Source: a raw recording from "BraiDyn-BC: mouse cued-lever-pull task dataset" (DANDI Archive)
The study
Water-restricted, head-fixed mice trained over 15 sessions to pull a lever with the right forelimb within 1 s of a tone and hold it for a water drop, while the dorsal cortex was imaged. The collection was made to relate cortex-wide activity to movement and to behavioural change during learning.

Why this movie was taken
It is one excerpt, of no special selection, from training day 7 (awake female VG1-GC#109, VGluT1-Cre::Ai162, 125 days old). GCaMP6s in excitatory neurons reports population calcium, not single cells, through the intact skull. Left panel: blue-excited fluorescence, fixed contrast. Right panel: blue minus violet dF/F against each pixel's 25th percentile in the clip, -9.1% (black) to +25.3% (white), brighter = more active; some blood-flow signal may remain on vessels. Olfactory bulbs at top, visual cortex at bottom, left hemisphere on the left. 199 frames, 0 to 59.4 s, about 0.3 s apart, each averaging 9 raw frames, so faster changes are blurred. Scale not recorded. Tones (0.2 s) at 3.8, 21.7, 48.4 s; water at 4.0, 22.6, 48.6 s. Longer lever pulls at 4.0-8.8, 22.6-28.6, 49.1-54.2 s; many shorter pulls and licking bouts also occur outside the tones.

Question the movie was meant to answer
Does cortical activity change around tones, lever pulls, licking and water, and if so where and when?

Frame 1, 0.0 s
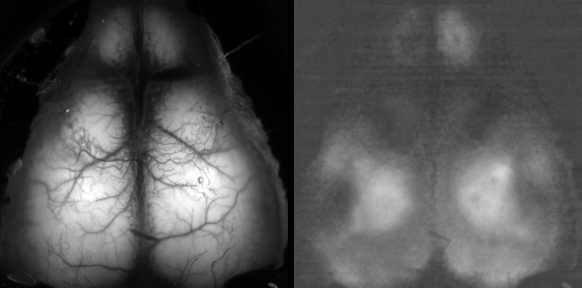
The excitatory neurons of this mouse's dorsal cortex carry GCaMP6s, so the signal reports calcium pooled across many cells and their processes, both rising and decaying more slowly than the spikes behind it. Frontal motor areas help plan and drive forelimb and tongue movements, somatosensory areas behind and lateral to them receive touch and body-position signals, and visual cortex lies most posteriorly; callosal and thalamic connections often coordinate the two hemispheres. The task will test how these areas change activity as a tone prompts a right-forelimb pull and water follows. The left hemisphere would be expected to carry most of the pull-related limb signal.

The cortex is already active 3.8 s before the first tone. Two nearly mirror-image territories in parietal cortex, probably limb and trunk somatosensory cortex, stand well above their low-activity baseline, with weaker lateral patches and modest elevation in posterior, presumably visual, cortex. Medial frontal cortex stays near baseline, and the right olfactory bulb is more active than the left. The lever is recorded as pulled at 0.0 s, without a tone, so limb feedback from a pull just ending is a likely source. The near symmetry means that more than a one-sided pull command is involved, perhaps posture or both forelimbs. The fluorescence panel mainly shows baseline indicator and vessel anatomy, so its bright regions do not by themselves mean activity.

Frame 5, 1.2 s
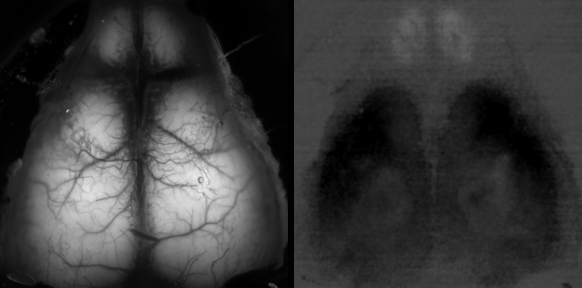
Excitatory populations across most of the dorsal cortex fall quiet together as the recorded pull ends, with no tone or water cue. Frontal motor cortex drops first: it is already below baseline at 0.3 s, more clearly on the right, while parietal and visual cortex remain active. The decline then takes in lateral sensory cortex and steepens after 0.6 s. By 1.2 s frontal and lateral cortex lie far below baseline, and the once-active parietal territories survive only as faint, slightly less depressed patches.

Frontal cortex began near baseline, so its fall is not just calcium clearing after a burst; ongoing firing probably decreased. No further pull or lick is recorded, and body movement over the first 2 s averages only 0.4 of the session mean, so a pause in movement, with less sensory feedback and less thalamic or neuromodulatory drive, is the most likely reason for the near-mirror symmetry. Incompletely corrected blood-volume change could deepen the dip. The olfactory bulbs stay above baseline and become more equal as the right falls, so the quieting is mainly cortical.

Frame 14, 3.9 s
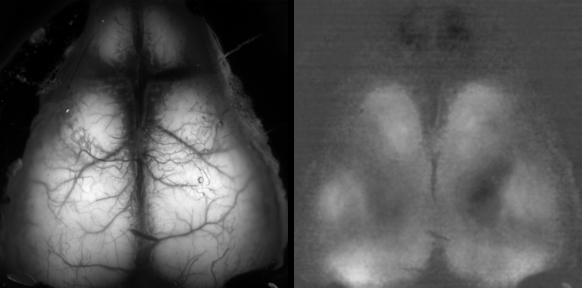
Frontal motor and lateral sensory cortex break out of the quiet state well before the tone, so their activity here is not cue-evoked. By 1.8 s both hemispheres carry paired frontal and lateral patches. These nearly collapse at 2.1 s, return by 2.4 s, and have weakened again at 3.6 s. The mouse neither pulls the lever nor touches the lick sensor in this time, and its body is almost still (0.2 of the session average over 2–4 s), so licking, pulling and gross movement are poor explanations. Whisking, which these sensors would miss, or internally generated activity before an action is more likely. The 2.1 s drop is fast for GCaMP6s decay alone, so incomplete blood-flow correction may exaggerate it.

Around 3.9 s, just after the 3.8 s tone and as the pull, the first lick contacts and the water drop all arrive at about 4.0 s, excitation spreads across most of dorsal cortex. Posterior, presumably visual, cortex rises most, especially on the left, while the right parietal territory stays low. This breadth suggests arousal or movement-related drive alongside any tone response; cue, pull, licking and water are too close to separate. The olfactory bulbs fall below baseline from about 2.1 s, independently of cortex.

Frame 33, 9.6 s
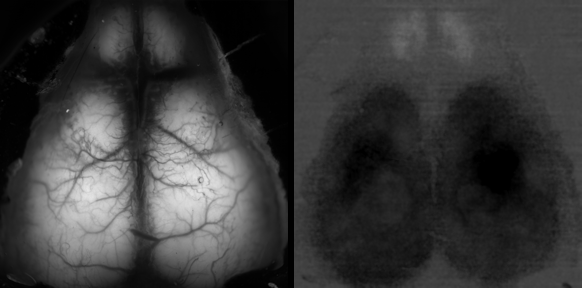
Activity passes from frontal motor and visual cortex to parietal cortex, where it persists through most of the lever hold, then the whole dorsal cortex quiets. By 4.8 s, just after water, both parietal territories are strongly active. By 5.7 s frontal and visual activity has largely subsided, while the parietal pair stays high through 7.8 s. This timing fits sustained posture and limb feedback, supporting the earlier limb-and-trunk somatosensory reading. Yet the right side, ipsilateral to the pulling limb, is just as engaged. At 5.7 s its anterolateral part, probably forelimb cortex, is at about 15% while its left counterpart is near baseline, so the left forelimb or bracing posture probably contributes.

Lateral, probably face or whisker, patches peak at 4.2 s during the first lick bout, dip, and strengthen again from 6.6 s, most on the right, as a second bout of lick contacts runs from 6.6 to 8.4 s. They outlast the parietal response, as expected of tongue, face or whisker input. The olfactory bulbs rise from about 5.1 s, possibly with altered sniffing.

Parietal activity is already fading at 8.7 s, just before release at 8.8 s. By 9.6 s cortex is far below baseline, resembling 1.2 s, while the bulbs stay elevated. Recorded body movement has dropped to 0.3 of average and licking has stopped, so loss of movement and its feedback probably contributes; uncorrected blood flow may deepen the dip, especially in right anterolateral parietal cortex.

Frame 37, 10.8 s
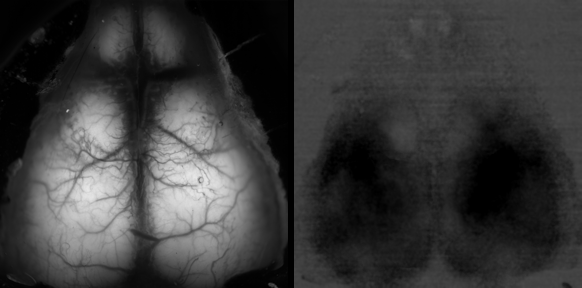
The post-pull quiet breaks up into regions: visual and midline cortex briefly recover while somatosensory cortex sinks further. By 9.9 s posterior visual cortex and a medial frontal strip, clearest on the left and probably secondary motor cortex, return close to baseline, so the cortex-wide suppression at 9.6 s does not hold as one state. This is release from suppression, not clear activation.

Between 10.2 and 10.5 s the low zone enlarges on both sides and takes in the parietal territories that were still faintly spared at 9.6 s, probably limb and trunk cortex. With the lever released, reduced limb feedback could lower firing there. Delayed blood-volume change after several seconds of strong activity is a serious alternative, particularly on the right, where the signal sits at the display floor and its true depth is hidden.

By 10.8 s visual cortex falls again, while the left medial frontal patch stays near baseline. The olfactory bulbs lose most of their elevation by 10.5 s.

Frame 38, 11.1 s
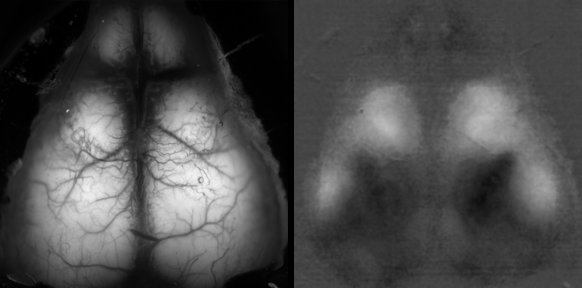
Excitatory neurons in frontal motor and lateral sensory cortex fire up together within one 0.3 s step as the mouse starts an uncued lever pull and licks, both recorded from 11.2 s, ending the quiet there with no tone or water. Paired frontal and lateral patches go from below baseline to well above it, almost equally in both hemispheres. A rise this abrupt fits a calcium response to a burst of firing better than slow blood-volume change.

The pattern resembles the frontal-lateral coupling seen around 1.8 s, but that came without pull or lick contact, so the network can be active without either. Here frontal cortex probably contributes to starting the tongue and forelimb movements, with face or whisker somatosensory cortex receiving the orofacial feedback. Bilateral licking would explain the symmetry, which argues against a purely right-forelimb command.

The parietal limb-and-trunk territories do not join in: they lift off their low point but stay below baseline, deepest on the right. Limb feedback may still be weak this early in the pull, or residual blood-flow signal may mask a response. Visual cortex recovers only toward baseline, while the olfactory bulbs stay just below it, unchanged by the frontal burst.

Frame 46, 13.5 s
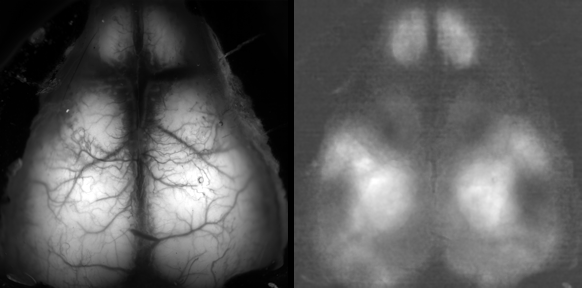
Activity again passes from frontal motor cortex to parietal cortex, now during uncued lever pulls at 11.2–12.2 and 12.8–13.7 s, so the sequence accompanies a self-initiated pull and needs neither cue nor reward. Frontal and lateral areas are still active at 11.4 s while the parietal territories return above baseline. By 12.0 s frontal activity has largely subsided and parietal cortex is rising, the right ahead of the left; the left catches up by 12.6 s, and both stay high through 13.5 s. This order fits a movement followed by sustained limb and trunk feedback. The right-hemisphere lead during the first pull suggests that left-body or postural input arrives first, rather than input from the pulling right forelimb.

Around the second pull the left anterolateral parietal focus, probably right-forelimb cortex, jumps from about 7% at 12.3 s to 20% at 12.9 s while its right counterpart barely changes, as expected for right-forelimb drive or feedback. Licking has stopped at 12.3 s, and lateral and frontal activity fades even though the lever is pulled again, so those areas seem to follow licking or movement onset more than the pull. Anterolateral bands, probably forelimb or face cortex, strengthen from 12.6 s. The olfactory bulbs climb steadily from 12.0 s, perhaps with sniffing.

The parietal rebound within 0.3 s makes slow blood-volume change alone an unlikely cause of the earlier deep dip.

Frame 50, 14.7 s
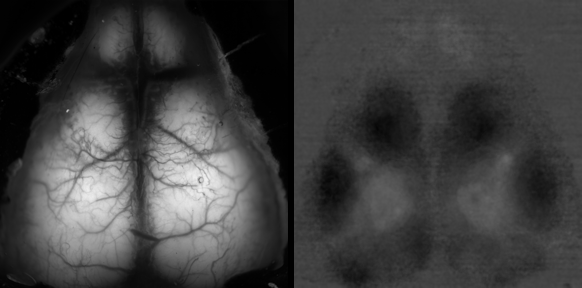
Excitatory populations across dorsal cortex quiet for a third time as the uncued pull ends at 13.7 s, again without tone or water, and regions drop out in order. Frontal motor and lateral, probably whisker or face, cortex lead, sinking below baseline on both sides by 14.1 s while the parietal territories stay strongly active. The anterolateral bands fade next to them, then visual cortex dips from 14.4 s. By 14.7 s the parietal pair is only slightly above baseline.

This repeats the frontal-first, parietal-last order seen before 1.2 s, suggesting a recurring cycle in which movement ends and limb or postural feedback fades last. The records fit: no pull or lick follows, and body movement falls from 1.4 to 0.4 of the session average. The parietal decline over about a second could largely be calcium clearing after firing drops. The deeper frontal and lateral dips imply reduced firing, perhaps exaggerated by delayed blood-volume change.

The olfactory bulbs fall with cortex, from strong activity to near baseline, so they do not simply oppose frontal cortex.

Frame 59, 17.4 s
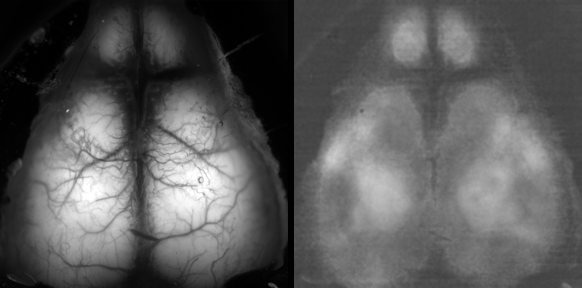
Excitatory populations leave the third quiet period in two steps, a failed restart and then a sustained, cortex-wide rise with an uncued pull. At 15.0 s small frontal and lateral patches, the lateral one stronger on the left, rise above baseline while the parietal pair keeps fading. By 15.6 s they have collapsed into a deep bilateral low, worst in anterolateral cortex, so brief frontal-lateral activation does not always hand on to parietal cortex. No lick contact, pull or strong body movement is recorded then; a whisk or an internally generated event is possible.

A weak, broad rise that includes frontal cortex begins by 16.2 s, as the mouse pulls (16.1–16.9 s) and licks (16.2–16.8 s); the parietal pair strengthens by 16.5 s and anterolateral bands by 16.8 s, first more broadly on the right. By 17.4 s both are strong on both sides although the pull and licking have ended and only a brief pull is recorded, while body movement stays high, about 1.5 times average. Unlike at 12.0 s, frontal cortex stays active and visual cortex rises too, so whole-body movement and arousal probably add to the drive. The olfactory bulbs go from near baseline at 16.8 s to strongly active, perhaps with sniffing, this time alongside frontal activity.

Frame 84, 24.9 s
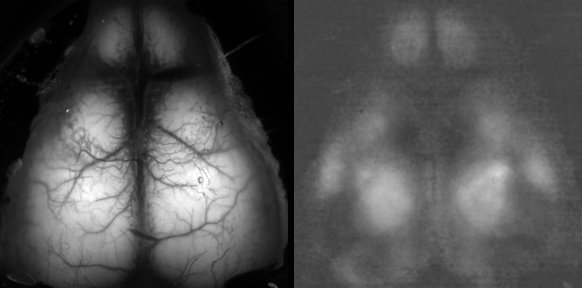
Excitatory populations first build to a large activation tied to body movement, then respond around the second tone with the clearest left-sided pull response so far. Medial frontal cortex peaks at about 18.0 s, near 20%; posterolateral and visual cortex follow at about 18.9–19.2 s, and the left parietal territory rises again to about 25% by 20.1–20.4 s. Only brief pulls at 17.4 and 18.1 s and no licks are recorded, but body movement runs at about 1.5 times average, so whole-body movement and arousal are likelier drivers than lever work. By 21.0 s frontal spots and lateral, probably whisker, cortex are suppressed while visual cortex stays high.

Frontal cortex lifts above baseline and lateral cortex starts back up at 21.9 s, right after the 21.7 s tone and as licking begins but 0.7 s before the longer pull, so tone, licking or preparation must account for that step. At 22.5 s, as the pull and water arrive, two compact foci flare in left anterior and anterolateral parietal cortex, probably forelimb somatosensory cortex, at about twice the right side's level, fitting right-forelimb movement and feedback. Part of this left bias was already present from 19.2 s with no pull, so it is not purely pull-evoked. By 23.7 s the response is more symmetric; at 24.9 s a small right focus appears despite the continuing hold. Visual activity and the olfactory bulbs fall around the tone; the bulbs recover by 24.9 s.

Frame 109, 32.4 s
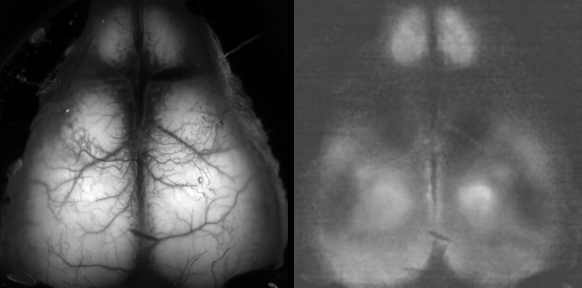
Lever release again comes with loss of frontal and somatosensory activity, but this time visual cortex stays engaged, even peaking at 29.4 s after the 28.6 s release. Parietal activity weakens mid-hold around 26.1 s while paired lateral foci persist with continued licking, then excitation broadens by 27.0 s into anterolateral and visual cortex. By 30.0 s the parietal pair is only slightly above baseline, and frontal and lateral, probably whisker, cortex lies at or below it. Body movement stays high after this release, 1.4 times average against 0.3 after the first long pull, so the cortex-wide low seems to need the body to go still, not just the lever to be let go.

A narrow band at the right somatosensory-visual border grows from about 26.7 s, peaks around 28.5–28.8 s and is gone by 30.0 s. It crosses rather than follows the large vein there, favouring local neuronal activity, perhaps left-whisker or visual input.

Frontal and lateral activity returns modestly from 30.3 s with uncued pulls and licks (30.2–31.7 s), with anterolateral bands clear by 31.2 s. A compact right parietal focus strengthens by 32.4 s, probably left-hindlimb or trunk input, while frontal cortex fades back to baseline. The bulbs, strongly active from 28.5 s, stay high, perhaps with sniffing.

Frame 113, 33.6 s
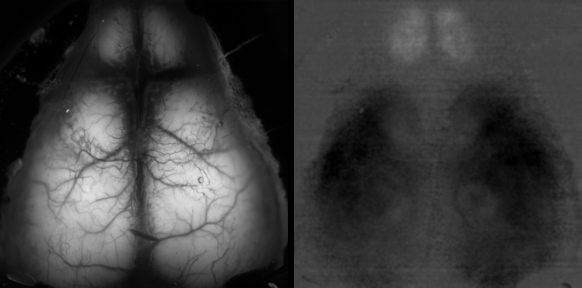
Excitatory populations enter a fourth cortex-wide quiet period about 1.5–2 s after an uncued bout of pulling and licking ends at 31.7 s, with no tone or water. Frontal motor cortex leads again. Visual cortex and the anterolateral bands lose most of their activity by 33.0 s, and lateral, probably whisker or face, cortex then sinks deepest. The parietal pair fades last, reaching baseline or below by 33.6 s, which fits limb or postural feedback outlasting the movement. Body movement over these 2 s still averages 0.8, so the mouse was probably not still throughout.

The compact right parietal focus fades from its centre, leaving a faint ring by 33.3 s. Its most active core may be adapting or locally inhibited, but delayed local blood-volume increase, incompletely corrected, would darken the same core. A small posteromedial left focus also lingers to 33.3 s.

At 33.6 s medial frontal cortex lifts slightly while lateral cortex still falls, so the suppression shifts laterally. The olfactory bulbs decline but stay above baseline.

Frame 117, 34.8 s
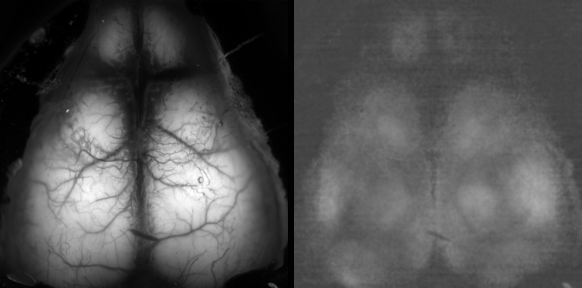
Excitatory populations restart from the fourth quiet period in an ordered sequence that leads into an uncued bout of licking (from 34.5 s) and pulling (from 34.6 s). Medial frontal, probably secondary motor, cortex and visual cortex are released first, at 33.9 s, about 0.6 s before the first contact, while somatosensory cortex stays suppressed and its anterolateral part reaches the display floor on the right by 34.2 s. A compact posterior left visual focus brightens then, with a weaker right partner. By 34.5 s, as contact begins, paired frontal patches and lateral, probably whisker or face, cortex fire up together, and by 34.8 s excitation covers most of dorsal cortex.

This repeats the sequence before the 11.2 s pull, so medial frontal and visual recovery may belong to preparation of a self-initiated action. In another self-paced lever-pull task, mice moved less and widefield signals went through a negative phase for seconds before rewarded pulls (PMC9671502), which fits this quiet lead-in. The lateral response is larger on the right, perhaps from stronger left-whisker input. This time the compact right parietal focus joins at once, its previously dim centre now bright, so any adaptation or inhibition there was brief. The olfactory bulbs continue a decline toward baseline that began while frontal cortex was also falling, so they are following a slower course rather than simply opposing it.

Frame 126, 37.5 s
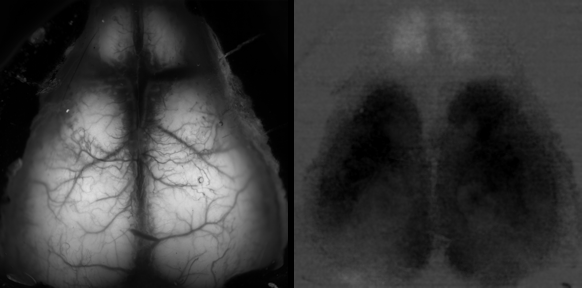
Excitatory populations run through another frontal-to-parietal sequence during an uncued pull, then enter a fifth cortex-wide quiet period soon after the lever is released at 36.5 s. By 35.4 s both parietal territories are strong while lateral activity, probably whisker or face, shrinks to compact foci; it fades further as licking ends at 35.9 s. Frontal activity subsides as the anterolateral bands, probably forelimb or face cortex, build to a near-symmetric peak at 36.3–36.6 s, consistent with bilateral movement and feedback late in the pull. The olfactory bulbs rise alongside, perhaps with sniffing.

Paired midline streaks at 35.4–36.0 s follow the sagittal sinus and its tributaries, so they more likely reflect blood-flow or brain-motion residue than neuronal firing.

By 37.2 s frontal cortex is far below baseline, while the anterolateral bands and parietal pair are only relatively spared; by 37.5 s the low engulfs them. This 0.6 s plunge is fast for GCaMP6s clearance alone, so blood-flow residue probably deepens a real firing drop. The right parietal dim core recurs during both activity and decline, weakening adaptation as its explanation and favouring a fixed vascular or anatomical feature.

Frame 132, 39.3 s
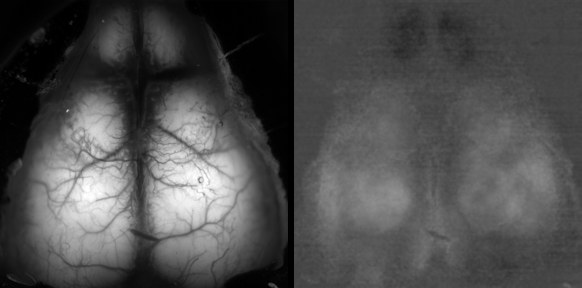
Excitatory populations escape the fifth quiet period on a second attempt, which coincides with an uncued pull and licking from 38.9 s. At 37.8 s paired medial frontal, probably secondary motor, patches rise above baseline and lateral, probably whisker or face, foci recover to about baseline, but somatosensory cortex between them stays suppressed. The burst fades by 38.1 s, and by 38.4 s somatosensory cortex is at the display floor while medial frontal and visual cortex are relatively spared. As at 15.0 s, a brief frontal-lateral event fails to recruit parietal cortex, and again no pull or lick contact is recorded with it.

Medial frontal cortex fires up again at 38.7 s, more on the left, about when the pull and lick contacts begin (38.9–39.9 s), and this time activity passes backward: left lateral and parietal cortex rise at 39.0 s, and both parietal territories are clearly raised by 39.3 s, the left more, as the frontal patches fade. Limb and orofacial feedback from an executed movement probably separates this from the failed start. The faint right parietal ring recurs at 39.0 s, and the midline streaks again look vascular or motion-related. The olfactory bulbs dip slightly below baseline as cortex recovers.

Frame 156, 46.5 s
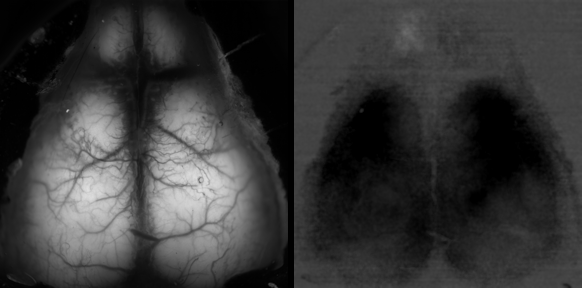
Excitatory populations alternate between a parietal and a frontal state and fall quiet twice, all before the 48.4 s tone. At 40.5 s, just after the pull ends, the parietal pair and anterolateral bands are strong on both sides while medial frontal cortex dims, consistent with limb, trunk and face feedback. By 41.4–41.7 s this has reversed: paired frontal and lateral, probably whisker, foci are active over suppressed parietal cortex, with no pull or lick recorded. They do not hand over; the foci vanish by 42.0 s and most of cortex sinks into a sixth quiet by 42.6 s, with the right parietal strip at the display floor. It is another failed start.

A new, broader frontal burst at 42.9 s comes with an uncued pull and licking (43.1–44.9 s). Lateral cortex follows by 43.2 s and parietal cortex is strong by 43.8–44.1 s, so the handover again accompanies executed movement. The right somatosensory-visual border band returns by 45.3 s. The right parietal territory is bright, but its small dim core persists within it, which supports a fixed local feature.

After release, body movement drops to 0.5 of average, and by 46.5 s a seventh quiet leaves frontal and anterolateral cortex lowest, at the display floor, perhaps deepened by blood flow. The olfactory bulbs, well up at 45.6 s, fall with cortex; only the left stays above baseline.

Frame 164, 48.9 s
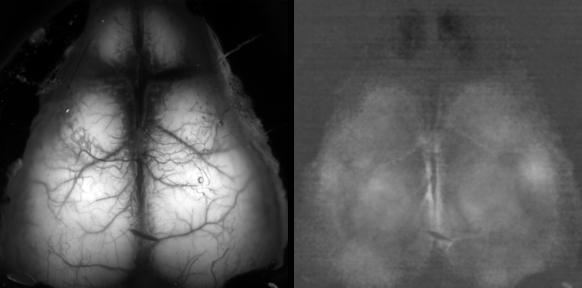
Excitatory populations leave the seventh quiet period briefly, fall quiet again at the tone, then rise across most of dorsal cortex just after tone and water. Medial frontal cortex is released first, at 46.8 s; a short lick contact (46.9–47.1 s) follows, with left visual cortex up at 47.1 s and paired lateral foci, probably face or whisker cortex, by 47.4 s. By 48.0 s frontal and lateral cortex have sunk again, leaving a weak, almost purely right parietal response with an anterolateral focus, which suggests left-limb or trunk input rather than preparation of the right-forelimb pull. By 48.3 s nearly the whole cortex is below baseline, so the 48.4 s tone arrives in a quiet state.

By 48.6 s cortex has lifted back to about baseline within 0.3 s, and left medial frontal and visual patches stand out; a brief pull, the first licks and water all come at this moment. Left visual cortex was also active without a tone at 47.1–47.4 s, so this need not be cue-evoked. By 48.9 s frontal, parietal, visual and right lateral cortex are all elevated, with a compact left parietal focus, just before or as the longer pull begins at 49.1 s, so the short pull, licking, reward and arousal may all contribute. The sharp midline streaks probably reflect motion or blood flow. The olfactory bulbs stay below baseline, partly recovering.

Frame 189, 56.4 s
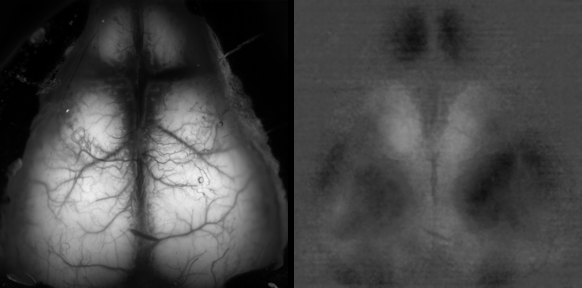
Excitatory populations repeat the first long pull's sequence: parietal activity through the hold, quiet after release, then a frontal restart. By 50.1 s both parietal territories are strong while medial frontal cortex is close to baseline, consistent with limb and postural feedback. The right anterolateral strip, ipsilateral to the pulling limb, is about twice as active as the left (16% against 7%), so this pull has the opposite bias to 22.5 s and forelimb-related activity is not reliably contralateral. The parietal pair weakens by 52.8 s as lateral foci, probably face or whisker, persist with continued licking. At 54.0 s, just before release at 54.2 s, activity spreads to posterolateral and right medial visual cortex, peaking at 54.3 s, perhaps with whisking or arousal.

By 55.2 s the parietal pair has sunk to or below baseline while lateral and posterolateral activity lingers; most of cortex is below baseline by 55.5–56.1 s. At 56.4 s paired medial frontal, probably secondary motor, cortex is active over suppressed parietal cortex as an uncued pull and licking begin (56.4–56.5 s). The right strip most active at 49.8–50.1 s is now the lowest, which fits delayed blood-volume increase or local after-suppression. The olfactory bulbs, high at 54.0–54.9 s, drop below baseline by 55.5 s together with cortex, before the frontal rise.

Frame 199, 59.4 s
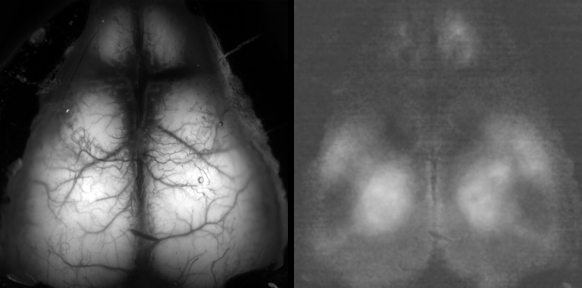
Excitatory populations complete another frontal-to-parietal handover, without tone or water but during an uncued pull (56.4–58.1 s) and licking (56.5–58.8 s). The medial frontal pair gives way by 57.0 s to a moderate rise across most of dorsal cortex. Frontal activity then fades by 57.9 s, while a compact right lateral focus, probably left-whisker or face cortex, stands out during the lick bout. The parietal pair strengthens in stages through 58.8 s and dominates at 59.4 s, after pulls and licks have stopped but with body movement at 1.7 times average, beside broad anterolateral bands. This is consistent with sustained limb, trunk and face feedback from self-initiated movement.

The right strip lowest at 56.4 s is back above baseline within 0.6 s, so slow blood-volume change alone is unlikely to explain that low. Midline vessel streaks from 57.0 to 58.8 s may mark body or brain motion or blood flow in the sinus.

The olfactory bulbs recover as frontal activity fades, the right more by the end. The clip thus ends much as it began, with paired parietal activity and a stronger right bulb, suggesting a recurring movement-linked state on which cue and pull responses are superimposed.

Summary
Excitatory neurons of the dorsal cortex work here as a few coupled, mostly bilateral networks that follow the mouse's own actions, and pooled GCaMP6s calcium reports their shifts. One network joins frontal motor with lateral, probably whisker or face, cortex, often while parietal cortex is suppressed (11.1, 41.7, 56.4 s). The other is the parietal pair, probably limb and trunk somatosensory cortex, often with anterolateral bands (0, 13.5, 24.9, 40.5, 59.4 s); it follows recorded body movement most closely. Activity repeatedly passes from the first to the second as pulling and licking begin, cued or not (11.1–13.5, 34.5–36.6, 38.7–39.3, 42.9–44.1, 56.4–59.4 s), as expected if movement is followed by limb and postural feedback. Frontal-lateral bursts without a recorded pull or lick fail to recruit parietal cortex (1.8–2.4, 15.0, 37.8, 41.7 s). Widespread quiet fills the gaps between pull and lick bouts, near 1.2, 9.6–10.8, 15.6, 33.6, 37.5–38.4, 42.6, 46.5, 48.3 and 55.5–56.1 s, with blood-flow residue probably deepening it.

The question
Yes for pulling and licking, less clearly for tone and water. Outside pulls and lick contacts frontal cortex averages about 0% and lateral cortex 0%; during them they average 5% and 7%. Parietal cortex goes from 4% to 11%, while visual cortex hardly differs (3% and 4%). Nearly all deep quiet falls outside the bouts. Uncued bouts from 11.2, 16.1, 30.2, 34.5, 38.9, 43.1 and 56.4 s bring activity like the cued ones. The link also appears in this mouse's day-1 excerpt but is weak on day 11. It is not exclusive: the large activation at 17–21 s has only brief pulls and no licks but strong body movement. Around the tones, activity spreads at 3.9 and 48.9 s, and frontal cortex rises at 21.9 s with licking, 0.7 s before the long pull. Left parietal foci, probably right-forelimb cortex, flare at 12.9 and 22.5 s, but the right leads at 5.7 and 50.1 s, so there is no steady bias opposite the pulling limb. Pulls, licks, tone and water overlap too much for three trials to separate. Licking after pulling stops, and the reverse, is rare; at 12.8–13.7 s a pull without licking keeps parietal activity high while frontal and lateral activity fades.

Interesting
1. Frontal-lateral bursts hand over to parietal cortex when a pull or lick follows and collapse when none does. They could be whisks, or actions prepared and not executed. In another self-paced lever task, mice moved less and widefield signals showed a negative phase for seconds before rewarded pulls (PMC9671502). The sequence is clear, but its cause is a guess. Aligning many bursts to whisker and body video, then silencing frontal cortex, would test it.

2. The olfactory bulbs do not simply oppose frontal cortex: at the same moment the two are unrelated, but the bulbs tend to rise about 1.2 s after it, and about as late in two other sessions of this mouse. The lag makes them look opposed at transitions. Sniffing or arousal after a movement begins could explain it. I am fairly sure of the delay and unsure of its cause. Respiration recording, then nostril blockade, would test it.

3. Right parietal cortex holds a small core that is dimmer than its surround in about nine-tenths of frames, in both active and quiet periods, but brightens with a compact local focus (32.4, 34.5–34.8 s). A fixed vascular or anatomical feature is most likely, with a separate body-part zone less so. Mapping by limb and trunk stimulation, with violet and haemoglobin imaging or two-photon recording, would separate them.

